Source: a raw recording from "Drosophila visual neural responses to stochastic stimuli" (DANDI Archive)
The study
The authors image neurons of the motion-detection circuit in the optic lobe of living fruit flies by two-photon microscopy while the flies view visual stimuli. They alter ion channel expression in single cell types to ask how the timing of excitatory and inhibitory inputs to the direction-selective T4 and T5 cells bears on speed tuning.

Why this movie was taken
It is one of many recordings comparing Mi1 axons (excitatory medulla inputs to T4) in control flies, flies overexpressing the potassium channel slowpoke, and flies expressing the bacterial sodium channel NaChBac. This is a female NaChBac fly. Single grey panel: GCaMP6f in Mi1 axons, brighter when calcium rises; excitation 930 nm. The clip is an excerpt (raw frames 6517-7296 of 11577), 4 raw frames averaged per movie frame, about 0.31 s apart, 0-59.69 s, timed at the stated 13 Hz (a header says 3 Hz, taken to be an error). Averaging hides faster changes. Frames appear already motion-corrected, which can leave jumps or black margins; 1 px smoothing, fixed contrast, no bleaching correction. Scale, orientation and the stimulus during the clip are not recorded. Horizontal stripes or uniform flicker are probably stray stimulus light. The excerpt was not chosen for its content and may be uneventful.

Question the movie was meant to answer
Does calcium in NaChBac-expressing Mi1 axons change over time during a visual-stimulus session, and if so where, when and with what time course?

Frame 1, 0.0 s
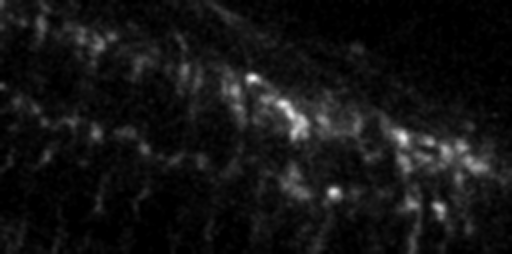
Mi1 neurons carry brightness-increment (ON) signals through the medulla, one cell per column. From other work, light falling on a point in the eye reduces inhibitory glutamate release from L1, and Mi1 depolarizes in a mostly graded way. Voltage-gated channels then admit calcium into its arbors, and acetylcholine released in the proximal medulla excites T4 dendrites. T4 compares such inputs from neighbouring columns, so how quickly Mi1 rises and decays should influence the speeds it detects. Here the axons also carry NaChBac, a bacterial voltage-gated sodium channel that opens on depolarization and inactivates slowly. It could amplify or prolong depolarization, and with it the calcium entry GCaMP6f reports.

At this moment the axons hold uneven baseline signal. Swollen arbors form a broad, beaded layer along the neuropil edge, and a thinner, dimmer layer runs roughly parallel, with faint processes crossing between and beyond them, as expected of columnar neurites cut obliquely. Which medulla layers these are is uncertain without orientation. A few varicosities, including a compact one in the deeper layer, greatly outshine their neighbours. They may hold more calcium, or simply more indicator or membrane in focus; only change over time can separate these.

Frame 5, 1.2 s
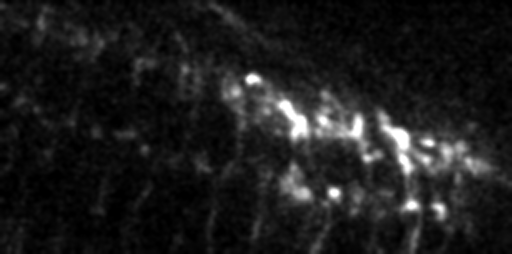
Calcium in the Mi1 axons falls and then surges in a subset of columns. Signal drops across nearly all arbors within about 0.3 s and stays low at 0.6 s, as if an earlier response were ending as voltage-gated calcium channels close and calcium is cleared. By 0.9 s a neighbouring group of columns climbs again, and by 1.2 s its arbors far exceed their starting level, while columns farther along the neuropil stay dim. The outer layer and the deeper varicosities beneath it rise together, as expected if depolarization spreads through whole axons.

Because the structures hold position and only some columns recover, a local visual input, probably brightening in their part of the visual field, explains this better than a focus shift, though the stimulus is unknown. NaChBac could boost the surge, but that needs the control flies. The compact deep varicosity dims and re-brightens too, so its brightness partly reflects calcium.

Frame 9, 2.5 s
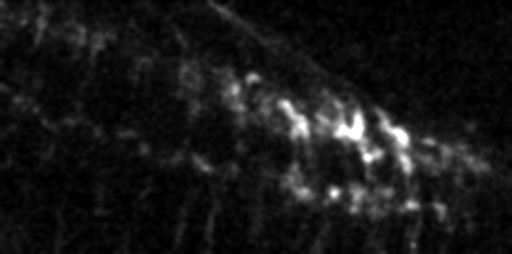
The surge passes its peak and subsides, but the Mi1 columns do so out of step, so calcium is set column by column rather than by one shared signal. The group stays high through about 1.8 s, then weakens across most arbors by 2.5 s. A compact outer varicosity and the arbors at the far end of the active group fade early. A middle column instead keeps gaining calcium until about 1.8-2.2 s and remains bright at 2.5 s; deeper varicosities near it strengthen over the same period, again consistent with depolarization shared along an axon.

The stagger has no clear sweep along the neuropil. Probably each column follows brightness at its own point in visual space, as spatially varied input would produce. Most active columns stay raised for about a second and a half, and the middle column for longer. Sustained input, slow NaChBac current, or calcium clearance and GCaMP6f decay could each contribute. The brightest arbors saturate the display, hiding their exact peaks, and a slight depth shift may explain some changes in thin neurites.

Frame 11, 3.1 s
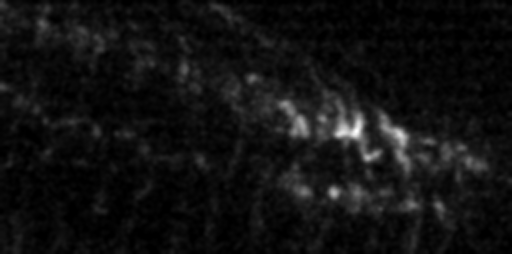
The active Mi1 columns now lose calcium together, as entry through voltage-gated channels falls below removal by pumps, exchangers and buffers. Both layers fade in step from 2.5 to 3.1 s: the outer arbors drop out of display saturation, and the deeper varicosities beneath them weaken, including the compact one. This fits repolarization along whole axons. Arbors that took little part in the surge change much less, which argues against bleaching or a general loss of light, although shifting thin neurites suggest a small change in depth.

The middle column still holds the most signal, so the columns keep their ranking as they decline. This fall is more gradual than the abrupt drop in the opening 0.3 s, so indicator decay alone probably does not set its pace. Residual calcium entry probably slows it, sustained by fading visual input or perhaps by lingering NaChBac current; without stimulus timing or control flies, these cannot be separated.

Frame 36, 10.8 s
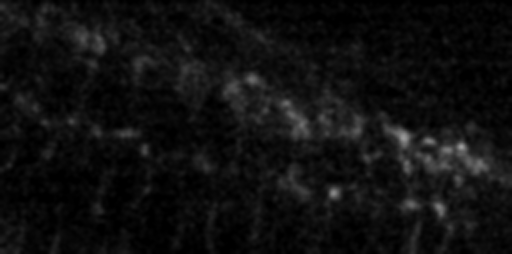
The surge ends in the middle Mi1 columns, and weaker, more widespread responses follow. Most of the fall comes between 3.1 and 4.3 s and is largely over by 5.5 s, apart from a brief rebound at 4.6 s, as expected once calcium entry stops and clearance empties the arbors. By 10.8 s the middle column, brightest at 3.1 s, is no brighter than its neighbours, so its lead was activity-driven calcium. Its hooked neurite dims with it. The compact deep varicosity still stands out after the collapse, so much of its brightness is probably resting calcium or dense indicator.

NaChBac therefore did not lock these axons in a depolarized state. Any prolongation lasted seconds at most.

Brief rises at 5.8, 7.4 and 9.8-10.2 s then involve almost the whole array, including opposite-end columns that took little part in the surge. Refocusing probably adds to the first. At 9.8 s, however, arbors in every region gain signal without becoming sharper, most of them to about one and a half to two times rest, so calcium probably entered many columns together, as broad ON input would cause. By 10.8 s this response is fading.

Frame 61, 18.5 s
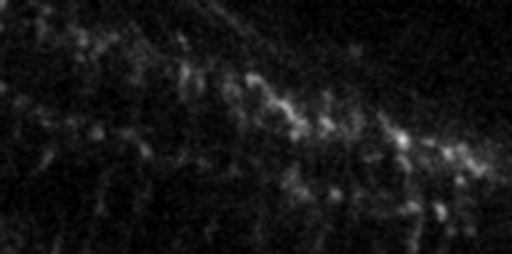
The Mi1 axons return to low calcium, and then a new response starts at the opposite end of the array before reaching the middle. The response at 9.8-10.2 s is gone by 12.0-12.6 s, and both layers stay near rest until 16.0 s. With no strong surge for several seconds, NaChBac does not make these axons fire calcium events continuously on their own.

From 16.3 s the opposite-end columns gain signal in both layers. Their deeper arbors nearly double by 16.6-16.9 s and the far-end columns rise with them, while the middle columns gain less. Slightly sharper focus probably adds to this, but the unequal gain suggests ON input to those columns. The two layers again rise together, as expected if depolarization spreads along whole axons.

By 18.5 s the opposite-end arbors have eased, and the outer arbors of the middle group, the elongated arbor and the far-end varicosities strengthen instead. The U-shaped arbor and the compact deep varicosity barely change, so their columns are probably not recruited. The rise remains far below the first surge.

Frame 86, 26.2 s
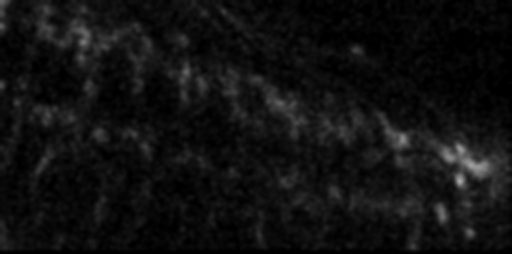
The weak response continues to a peak at 19.4 s, so it was a real one rather than a single raised frame. At that moment most Mi1 columns are above rest, the far-end columns most clearly in both layers, while the U-shaped arbor stays flat. Signal then falls in steps to a low level by 21.2 s. The elongated arbor's column does not simply decay slowly: it brightens again at 21.8 s, together with the U-shaped arbor, its hooked neurite and the compact deep varicosity, and alone at 23.1 s. Separate brief inputs to a few columns explain this better than slow clearance or a lingering NaChBac current.

By 24.9 s nearly every structure is dim, and the opposite-end arbors are clearly soft, so defocus adds to that low point there.

At 26.2 s the far-end column brightens strongly, and arbors at the opposite end gain signal too, while the middle group stays low. Input to those columns could produce this. However, the image is softer here than in neighbouring frames, other neurites appear and the compact deep varicosity fades, so a shift in depth could account for part of it.

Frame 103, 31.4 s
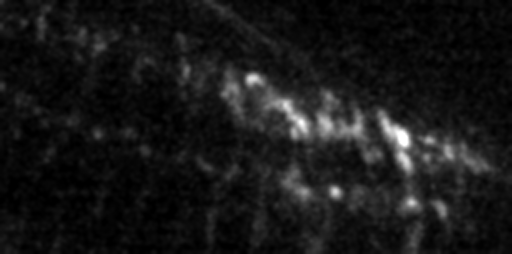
A second strong surge begins in the middle Mi1 columns, after a weaker, widespread response that came in bursts. Arbors in both layers, including those at the opposite end, gain signal at 28.0 s. They dip at 28.3-28.6 s, when the image also blurs, rise again from 28.9 to 30.2 s with the elongated arbor brightest, and subside by 30.5 s. Focus is normal at that last dip, so calcium itself probably fell. Broad, fluctuating ON input would produce such a pattern.

From 31.1 s the middle group and the elongated arbor climb again and by 31.4 s far exceed those levels. The deeper varicosities beneath them strengthen too, as expected if depolarization spreads along whole axons and opens calcium channels in both layers.

This time the opposite-end columns do not follow, so a local ON input probably drives the surge rather than a light or focus change. The axons could thus respond strongly again about half a minute after the first surge; NaChBac may boost the rise, but controls are needed. The far-end column's brightening at 26.2 s had largely faded by 26.8 s, so it was brief or partly a depth shift.

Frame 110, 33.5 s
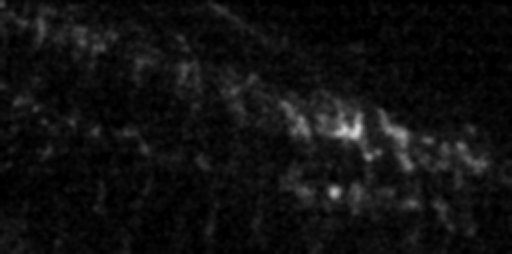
The second surge peaks and collapses column by column. The elongated arbor and its neighbouring outer arbors crest at 31.7-32.0 s, some saturating the display, then lose much of their calcium by 32.6 s as channels close and clearance takes over. The U-shaped arbor between them rises with them at first, holds its level, and gains calcium again until 32.9-33.2 s, with the hooked neurite below it still bright. It falls at 33.5 s, when the active group dims together while distant arbors change less, arguing against a general loss of light.

This column also peaked late in the first surge. The repeated lag suggests a similar spatial sequence of visual input, or perhaps a slower cell, though two events cannot decide. The compact deep varicosity brightens by 31.7 s and fades by 33.5 s, again reporting calcium on top of its resting signal.

Most columns stay above half their peak for about 1 to 2 s, and the U-shaped arbor for somewhat longer. NaChBac commonly produces plateau depolarizations lasting more than 100 ms in other neurons (PMC12487611), so it could stretch such a response, but it is again not holding the axons depolarized indefinitely.

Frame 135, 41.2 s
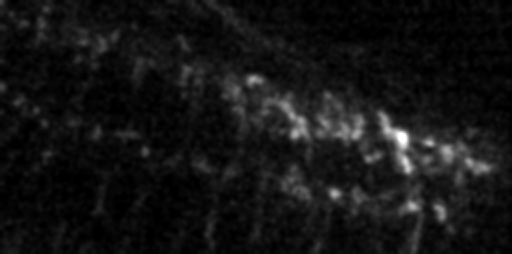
The Mi1 columns finish their second surge, many columns then respond weakly, and finally the elongated arbor leads a new surge by 41.2 s. The U-shaped arbor loses most of its signal by 34.8 s, and the array is near rest until 35.7 s. At 36.0-36.9 s the opposite-end columns brighten in both layers, their deeper arbors about doubling, together with the far-end columns. The elongated arbor and middle columns gain most at 37.5-37.8 s. Almost everything dims at 38.8 s without losing sharpness, so this is probably calcium falling across the array rather than defocus. Columns recover at 39.4-40.6 s, again nearly everywhere. Broad visual input that fluctuates in brightness would move so many columns up and down together.

By 41.2 s the pattern turns local. Calcium fills both limbs of the elongated arbor, saturating its centre, and a deeper varicosity beneath it brightens, as expected if depolarization spreads along one axon. Opposite-end arbors do not follow, so local ON input probably drives this, with any NaChBac boost untested. The U-shaped arbor rises only modestly and later, as in the second surge; whether it will peak late again is unknown.

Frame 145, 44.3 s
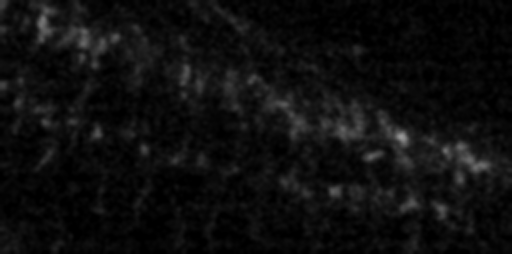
The third surge spreads to the U-shaped arbor, which again lags the elongated one. The elongated arbor is already strong at 41.2 s; the U-shaped arbor climbs steeply by 41.8 s, saturates the display at 42.2-42.8 s, and still outshines its neighbours at 43.4 s. Its hooked neurite and the deeper varicosities beneath it strengthen by 42.2 s, as expected if depolarization opens calcium channels along the axon.

A late peak in all three surges makes chance less likely, but a repeated sequence of visual input and a slower cell both remain possible.

Decay is gradual until 43.7 s, then steep, with most of the active group near baseline at 44.3 s. The hooked neurite also changes shape, so a depth shift probably exaggerates that last drop. Meanwhile outer arbors at the opposite end of the layer brighten from 43.7 s, arguing against general light loss and suggesting weak input to other columns. NaChBac again leaves the axons able to recover within seconds.

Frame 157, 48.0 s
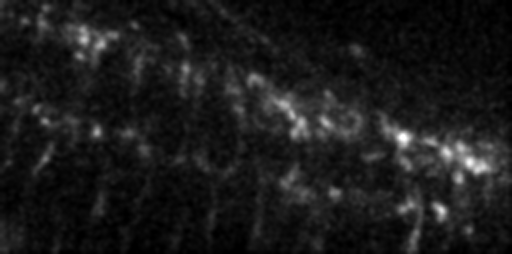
Mi1 calcium stays low for about three seconds, then rises abruptly across nearly the whole array. The decline after the third surge continues past 44.3 s, and the brightening at the opposite end of the layer fades by 44.9-45.5 s, so any input there was brief. Arbors only waver through 47.4 s. By 48.0 s the elongated arbor's centre, the outer arbors beyond it, the middle outer arbors and the opposite-end arbors all far exceed that low level, most of them at about twice rest. Deeper varicosities beneath the elongated arbor and its far neighbours also strengthen, as expected if depolarization spreads along whole axons.

This recruitment is much broader than in the three surges, probably reflecting ON input over most of the imaged visual field. Thin neurites brighten too, but they belong to the same axons, and fine structure is no sharper relative to the rest of the signal than 0.3 s earlier. Refocusing therefore explains the rise poorly. A uniform light increase also fits poorly, because the compact deep varicosity changes little and the hooked neurite stays faint. The U-shaped arbor rises only modestly, perhaps lagging again; one frame cannot show whether the response lasts.

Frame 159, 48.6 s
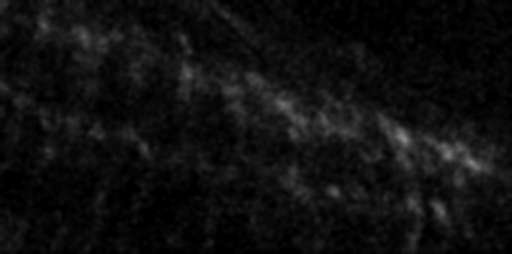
The broad response is brief: Mi1 calcium falls across nearly the whole array within about 0.6 s. By 48.3 s, while arbors are still well resolved, the outer arbors beyond the elongated one, the opposite-end arbors and the far deeper varicosities have already weakened, whereas the elongated arbor's centre and the U-shaped arbor hold up better. That unevenness fits calcium channels closing at different times in different columns, and a fall this fast fits the end of a short, shared input rather than a long NaChBac plateau.

By 48.6 s varicosities smear and thin neurites nearly vanish, so tissue movement or defocus exaggerates this last step. It does not account for all of it, because the broad glow of each layer, which blurring would spread rather than remove, has also dropped by roughly a third since 48.0 s. The inference of broad ON input therefore still stands. The U-shaped arbor shows no clear late peak this time, although the blur could hide a small one.

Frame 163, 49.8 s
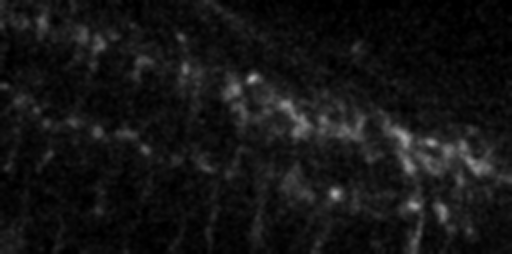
The Mi1 axons hold modest calcium through this interval, with no new surge. Most of the apparent recovery after 48.6 s is tissue returning to focus: varicosities and thin neurites resolve again in both layers by 49.2 s and stay fairly sharp through 49.8 s, including the compact deep varicosity and quiet columns at the opposite end. Yet overall signal stays well below its level at 48.0 s even with focus restored. The drop in between was therefore mainly a real fall in calcium, with blur on top.

Some calcium above rest may remain in the elongated arbor and its far neighbours, where both limbs and the deeper varicosities beneath are fairly bright, though well short of the earlier surges. A small varicosity beside the middle group is bright at 49.2 s, dips at 49.5 s and brightens again at 49.8 s, which could be weak local input or a slightly different depth. The U-shaped arbor stays modest and its hooked neurite faint, so no delayed peak like those in the three surges has appeared. NaChBac's role remains untested here.

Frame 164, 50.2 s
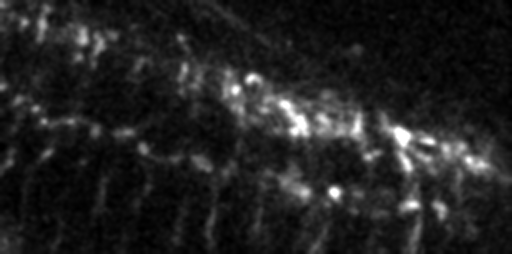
Calcium rises together in almost every Mi1 column within 0.3 s. The elongated arbor, the middle outer arbors and the U-shaped arbor roughly double and some saturate the display, but the opposite-end arbors also double and the deeper layer beneath them gains more than half. Measured against its own starting level, each column gains by a similar factor, unlike the three surges, in which the opposite-end columns hardly joined. The compact deep varicosity and the arbors around it strengthen too, as expected if depolarization opens calcium channels along whole axons.

Thin connecting neurites brighten as well, but arbors were already in focus at 49.8 s and are no sharper now, so refocusing does not explain a doubling. ON input over the whole imaged visual field, arriving at all columns at once, fits better; a general increase in light cannot be excluded from one step.

The U-shaped arbor rises in step with its neighbours here. If the input is simultaneous, its cell does not start late by itself, which favours a later input as the reason for its lag in the local surges. Whether the response lasts will show more; this step alone says nothing about NaChBac's effect.

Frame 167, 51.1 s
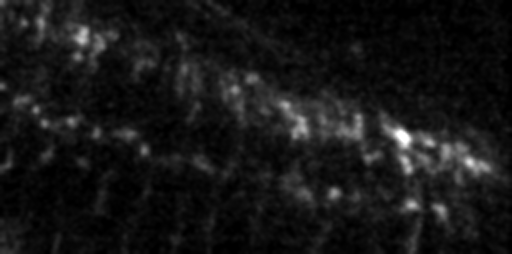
The array-wide response lasts about a second, long enough to rule out a brief flicker of focus, and columns now lose calcium at different rates. The middle outer arbors drop out of saturation by 50.5 s and keep weakening through 51.1 s, and the compact deep varicosity fades alongside them, as expected if repolarization closes calcium channels and clearance takes over in both layers. The opposite-end arbors in both layers instead hold nearly their full level through 50.8 s and stay well above rest at 51.1 s. Arbors stay sharp throughout, and a general change of light would not treat columns so differently.

The elongated arbor's centre stays very bright, and the deeper varicosity beneath it dips at 50.5 s but recovers, suggesting calcium entry continues there. The U-shaped arbor weakens early, with no delayed peak.

A slowpoke fly, recorded over the same stretch of its own session, shows a matching pair of array-wide rises, one short and one about a second long, each some 1.2 s earlier. Two animals would not share focus shifts, so a common visual stimulus probably drives both pairs. Their similarity also means this response need not depend on NaChBac.

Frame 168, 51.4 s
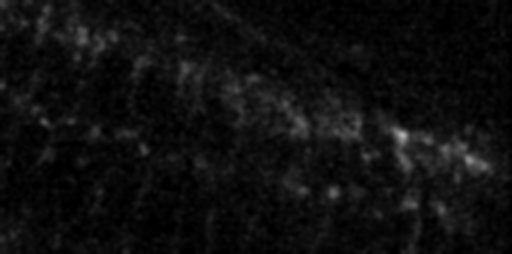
The array-wide response ends abruptly, and Mi1 calcium falls in nearly every column within 0.3 s. Signal drops by about 40-50% in both layers, in the opposite-end columns as well as the middle ones. The opposite-end arbors and the deeper varicosities beneath them, which largely held until 51.1 s, now fade together. Fine structure remains as distinct relative to the overall signal as it was at 51.1 s, so defocus is not the main cause. Shared input probably stopped for all columns at once, after which calcium channels close and clearance, together with fast GCaMP6f decay, brings the signal down. The matching response in the slowpoke fly ends equally sharply.

The elongated arbor's centre drops out of saturation and the deeper varicosity beneath it weakens, so the continued calcium entry suggested there at 51.1 s has ended. This arbor and its far neighbours remain the brightest in the array, which fits leftover calcium above rest. The compact deep varicosity dims less, consistent with its high resting signal. So abrupt a fall gives no sign that NaChBac holds these axons depolarized once the input stops.

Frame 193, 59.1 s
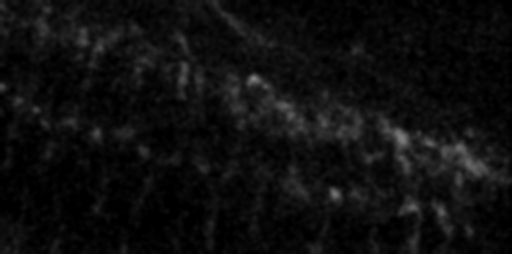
The Mi1 axons stay near resting calcium for most of these eight seconds, with only weak rises. The elongated arbor's centre and its far neighbours dim further by 52.6 s, so the calcium left after the array-wide response at 50.2-51.1 s has probably largely cleared.

The U-shaped arbor and its hooked neurite strengthen modestly at 53.2-54.2 s and fade by 55.4 s, without a preceding surge in the elongated arbor. At 56.3-56.6 s the far-end arbors rise along with opposite-end arbors in both layers, while the middle columns and compact deep varicosity change less. The outer arbors at the opposite end have mostly faded by 57.2 s, and the middle outer arbors rise slightly at 57.5 s. Weak, unevenly spread visual input could produce this sequence, as in the earlier widespread episodes, although some softening at 56.6 and 57.2 s shows that tissue depth also changes.

A small outer varicosity beside the middle group brightens by 57.5 s and is still raised at 59.1 s, possibly local calcium entry. The long quiet between 52 and 56 s again argues against self-sustained NaChBac activity.

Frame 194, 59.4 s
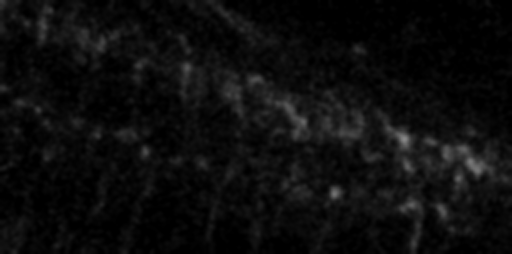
The Mi1 axons show no clear new calcium response in this 0.3 s step; they probably remain near rest while the tissue shifts slightly in depth. The small outer varicosity beside the middle group loses its bright, compact core and becomes a dimmer, broader arch. Next to it, separate beads of an outer arbor join into a more continuous strand, and thin neurites change shape and sharpness. Calcium clearance could dim a varicosity this fast, but it would not redraw neighbouring outlines, so a slightly different slice through the arbors fits better. The local calcium entry suggested at 57.8-59.1 s therefore now looks less secure.

The compact deep varicosity and the brighter far-end arbors hold nearly steady, which argues against a general loss of light and against coordinated depolarization across columns. With no surge under way, this step adds nothing about how NaChBac shapes the rise or decay of Mi1 calcium.

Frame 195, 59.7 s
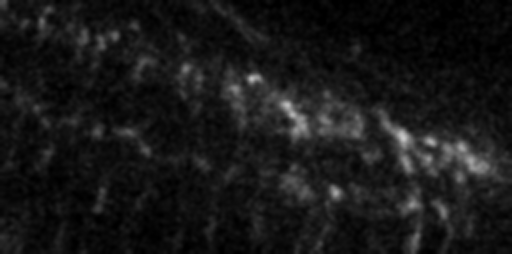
A widespread Mi1 response probably begins in this last step. Both limbs of the elongated arbor, the middle outer arbors, the far-end arbors and the diffuse deeper arbors below them strengthen by about two-thirds or more within 0.3 s, as depolarization spreading along whole axons could produce. The U-shaped arbor and the compact deep varicosity rise by about half, and most opposite-end arbors brighten too. On the active side fine structure is no sharper than at 59.4 s, so the gain there is probably calcium, driven by broad ON input. At the opposite end arbors resolve into separate beads at the same time, so part of the rise there is refocusing.

The small outer varicosity regains its compact core and more than doubles, which fits either a return to the earlier depth or renewed calcium entry.

The clip ends before persistence could show whether the response lasts. Across the clip, the clearest events are the three strong, column-specific surges and the array-wide response at 50.2-51.1 s, each reversing within seconds. NaChBac's share in them needs matched control flies and stimulus timing.

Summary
Mi1 neurons carry brightness-increment signals, one cell per medulla column, to T4. Depolarization, which NaChBac could boost, opens calcium channels in their arbors, and clearance then returns calcium toward rest. Two kinds of response appear here. Three strong, local surges involved the middle columns: the first rose at 0.9-1.2 s and had largely gone by 5.5 s, the second ran from 31.1 to about 34.8 s, and the third from about 41 to 44.3 s. They reached about three to five times resting brightness, while opposite-end columns hardly joined. Widespread responses also came and went, at 5.8-10.5, 16.3-20.6, 28.0-30.2, 36.0-40.6, 48.0-51.1 and 56.3-58.5 s, usually weak and uneven. The strongest, at 50.2-51.1 s, at least doubled the signal in most columns and ended within 0.3 s. Outer arbors and the deeper varicosities beneath them usually rose together, as expected if depolarization spreads along whole axons. The clip ends as another widespread rise probably begins.

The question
The movie answers this partly. Calcium clearly changes, locally in the middle columns, the U-shaped arbor and the elongated arbor, and at other times across the whole array. Surges build within about a second, keep most active columns above half-peak for about 1-2 s and reverse within a few seconds. Widespread responses can switch on and off within 0.3 s. A slowpoke fly, recorded over the same raw frames of its session, fluctuates in the same way about 1.2 s earlier (correlation 0.71 with the far-end columns, against at most 0.48 for shifted copies). A shared visual stimulus therefore probably drives the widespread responses, and focus shifts do not. The quiet gaps argue against sustained or self-driven NaChBac activity. NaChBac commonly gives plateaus longer than 100 ms in other neurons (PMC12487611), so it could still lengthen the surges. Typical event widths in single clips overlap (about 0.6-1.0 s in three NaChBac flies, 0.7 s in a control and 1.0 s in a slowpoke fly), but their stimuli may differ, so this cannot settle it. Real blur affects 24.9, 26.2, 28.6 and 48.6 s; saturation hides some peaks, and averaging hides faster changes.

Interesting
1. The U-shaped arbor began about 0.2-0.3 s after the elongated arbor in all three surges, close to one frame, and outlasted it by about 0.5-0.8 s. At 50.2 s, when all columns rose together, it did not lag. Its column therefore probably receives the local stimulus later, rather than its cell starting slowly, though a slower decay remains possible. Confidence is moderate. Mapping receptive fields and sampling faster would test it.

2. Each group of deeper varicosities followed the outer arbors above it more closely than it followed other columns, most clearly beneath the U-shaped arbor. Depolarization probably spreads through the whole axon. I am fairly sure of the match, less of the cause. Sparse labelling with volumetric imaging would trace each axon and measure coupling.

3. The strong local surges began near the end of widespread episodes or just after them, around 31 and 41 s, and the slowpoke fly shows no array-wide counterpart. They may follow local features of the stimulus, a rebound when it ends, or NaChBac's boost of a few columns. Confidence is low. Repeating one stimulus in control and NaChBac flies, with its timing recorded, would separate these.

